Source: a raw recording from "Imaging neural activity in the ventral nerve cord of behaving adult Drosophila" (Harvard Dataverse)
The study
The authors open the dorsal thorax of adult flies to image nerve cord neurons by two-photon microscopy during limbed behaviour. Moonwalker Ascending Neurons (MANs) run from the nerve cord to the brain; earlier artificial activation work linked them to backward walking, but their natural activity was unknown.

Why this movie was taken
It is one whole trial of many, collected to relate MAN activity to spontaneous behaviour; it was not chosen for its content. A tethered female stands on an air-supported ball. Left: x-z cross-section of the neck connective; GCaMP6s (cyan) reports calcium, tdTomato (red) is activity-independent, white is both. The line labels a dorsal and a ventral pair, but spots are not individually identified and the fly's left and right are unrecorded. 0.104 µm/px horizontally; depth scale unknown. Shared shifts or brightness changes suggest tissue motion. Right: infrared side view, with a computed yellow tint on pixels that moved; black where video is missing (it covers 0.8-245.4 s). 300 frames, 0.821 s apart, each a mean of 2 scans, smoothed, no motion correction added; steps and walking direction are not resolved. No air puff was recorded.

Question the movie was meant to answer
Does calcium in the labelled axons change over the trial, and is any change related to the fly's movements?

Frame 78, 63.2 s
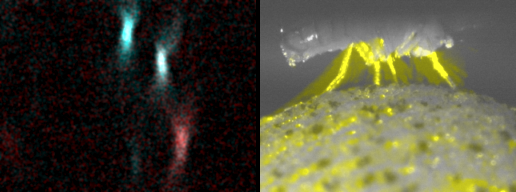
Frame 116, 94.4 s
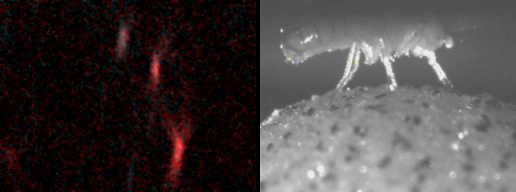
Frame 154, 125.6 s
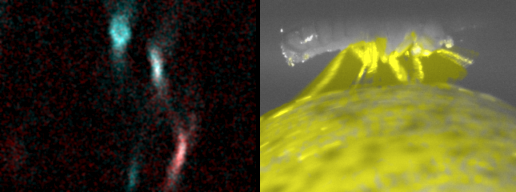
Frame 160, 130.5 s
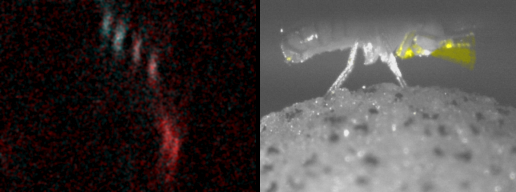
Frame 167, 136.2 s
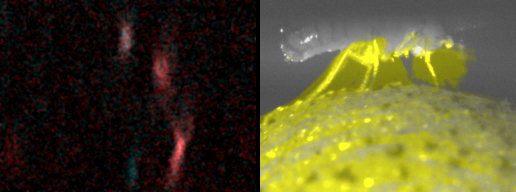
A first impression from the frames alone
Deep Moonwalker axon and upper pair are driven separately: one follows walking onset, the other joins late or not at all. Seen: the deep axon gains GCaMP6s relative to tdTomato within 1-2 s of several walking onsets (50.1, 96.9, 134.6, 164-166 s) while both upper axons stay low. It peaks without them at 227.3 and 235.6 s, and at 238.0 s it is GCaMP6s-rich while both upper axons are tdTomato-dominated. The reverse occurs at 200-205 s, when the upper pair is high and the deep axon low during walking. Opposite ratio changes in one plane are hard to explain by tissue motion. Inference: the dorsal and ventral Moonwalker pairs may send the brain different messages, general walking versus a narrower action. Which profile belongs to which pair is unknown.

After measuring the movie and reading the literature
Deep and upper moonwalker fibres carry different signals
In two of two flies where they could be told apart, deep nerve fibres labelled with the moonwalker neurons followed a different time course from the upper pair; in one fly only, the deep fibre also rose before the upper pair at 11 of 12 walking starts.

The test that matters most for the reader's 'walking onset' reading came out against it: in fly 4, the only other movie with resolved deep profiles, deep gains exceeded upper gains at only 4 and 3 of 12 walking onsets. Pushing, walking direction, turning and cell identity could not be tested.

What survives is the separation. Moonwalker Ascending Neurons run from nerve cord to brain; the line labels a dorsal and a ventral pair, and the source paper analysed only the dorsal pair, tying its synchronous events to a six-leg push on the ball. In this movie the two upper profiles share one time course (r=0.97), while the deep profile correlates with them at 0.40-0.45. With walking and tissue position removed, the upper pair stays at 0.95 and deep-upper falls to 0.06-0.11, within chance. The deep axon rises while the upper pair stays low near 51, 166, 227 and 236 s, and the reverse occurs at 200-204 s. At 12 of 12 onsets the deep axon gained more, and it rose first at 11 of 12. The separation is partial: both were high in 67 of 171 sustained-walking frames.

Fly 4 repeats the separation: upper-upper 0.97, deep-deep 0.49, deep-upper 0.17-0.25, and 0.02-0.15 after correction. So 2 of 2 testable flies, one trial each; two fly 1 movies are untestable, and one dim deep profile there copied the upper pair.

Artefacts do not explain it. The deep ratio is independent of its red signal, its halves agree at 0.98, and the result holds in low-motion frames. Averaging two scans limits timing to about 0.8 s but cannot create opposite changes lasting seconds. A single drive with delay and threshold fails: deep history does not predict the upper pair (R2 -0.03), whereas one upper axon predicts the other (0.94). Strong adaptation was not modelled.

Inferred, not seen: upper = dorsal MANs, deep = ventral MANs. Deep profiles follow walking in both flies (r 0.45-0.62), but significantly better than the upper pair for only one of three profiles. The candidate partner spot C does not share the deep axon's residual activity, so a single ventral-pair message is unproven.

In print, the source covers the dorsal half. The later screen (PMC10076225, passages read) reports MANs encoding pushing and backward walking and, weakly, forward walking; I found no dorsal-ventral comparison, but its per-ROI figures were out of reach. New is the separate deep time course. Decisive test: regress all four profiles on ball velocities and pushing across the deposit.

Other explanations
1. Tissue motion, focus, registration or averaging: should move profiles together or make the ratio follow position. D ratio is independent of its red signal, position explains 10%, opposite changes occur within single frames, and the result survives in low-motion frames. Averaging 2 scans blurs timing below 0.8 s but cannot make multi-second opposite changes. About 3%.
2. One shared drive with higher threshold or slower kinetics in the upper pair: would make upper predictable from deep. Cross-validated lagged-plus-threshold model fails (R2 -0.03) and 5 of 12 upper rises lack a deep rise. Strong adaptation not modelled. About 8%. A weak common input is not excluded (raw r about 0.4 main, about 0.2 fly 4).
3. Deep profile is another axon type in the line, not a ventral MAN. Two deep profiles in fly 4 and the paper's ventral pair argue against. About 15-20%.
4. Noise in dim axons: excluded in main (noise 0.046, range 0.7); in fly 4 it may lower correlations, deep-deep being 0.49. About 3% main, 15% fly 4.
5. Deep signal reflects turning or one-sided stepping rather than walking onset: untested; compatible with separate drive. About 25%.
6. Onset order is a quirk of this fly or trial: supported by fly 4 (4/12, 3/12). About 55%.

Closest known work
Nearest opened: PMC6197219 (source): dMANs synchronous and push-associated - same for the upper pair. New: time course of deep profiles, and its separation from the upper pair.
PMC10076225 (passages read): screen including MAN-spGal4; MANs encode pushing and backward walking, more weakly forward walking; many other ascending neurons encode walking. Differs: no dorsal-ventral MAN comparison in the passages found; Extended Data figures, which may list separate MAN ROIs, not viewable.
Bidaye et al. 2014 (cited in source; not opened): activation of MANs, not recording.
PMC11446846 and PMC12222017 (opened for term searches only): no MAN activity found.
PMC10168698 (abstract only): walk-related brain-wide activity, not MANs.

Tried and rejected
Motion/focus: rejected (red, position, split-half and low-motion tests). Bleaching, duplicates, saturation: none that matter. Single drive with lag and threshold: rejected by cross-validation. Deep-first onset in fly 4: tested, came out against (4/12 and 3/12; latencies 4 first, 4 tied, 4 later, and 6 first, 2 tied, 4 later). Deep follows walking better than upper: difference not significant in main (CI -0.05 to 0.43) or fly 4 D (CI -0.08 to 0.52), positive for fly 4 D2 (0.06 to 0.57). Upper rises tied specifically to tissue jolts: deep rises are too in main, neither in fly 4. Fly 1: one deep profile copied the upper pair (r=0.72) but its ratio depended on its own red signal (r=-0.5); others noisy; none followed walking. Pushing and turning: cannot be measured with one snapshot per frame.

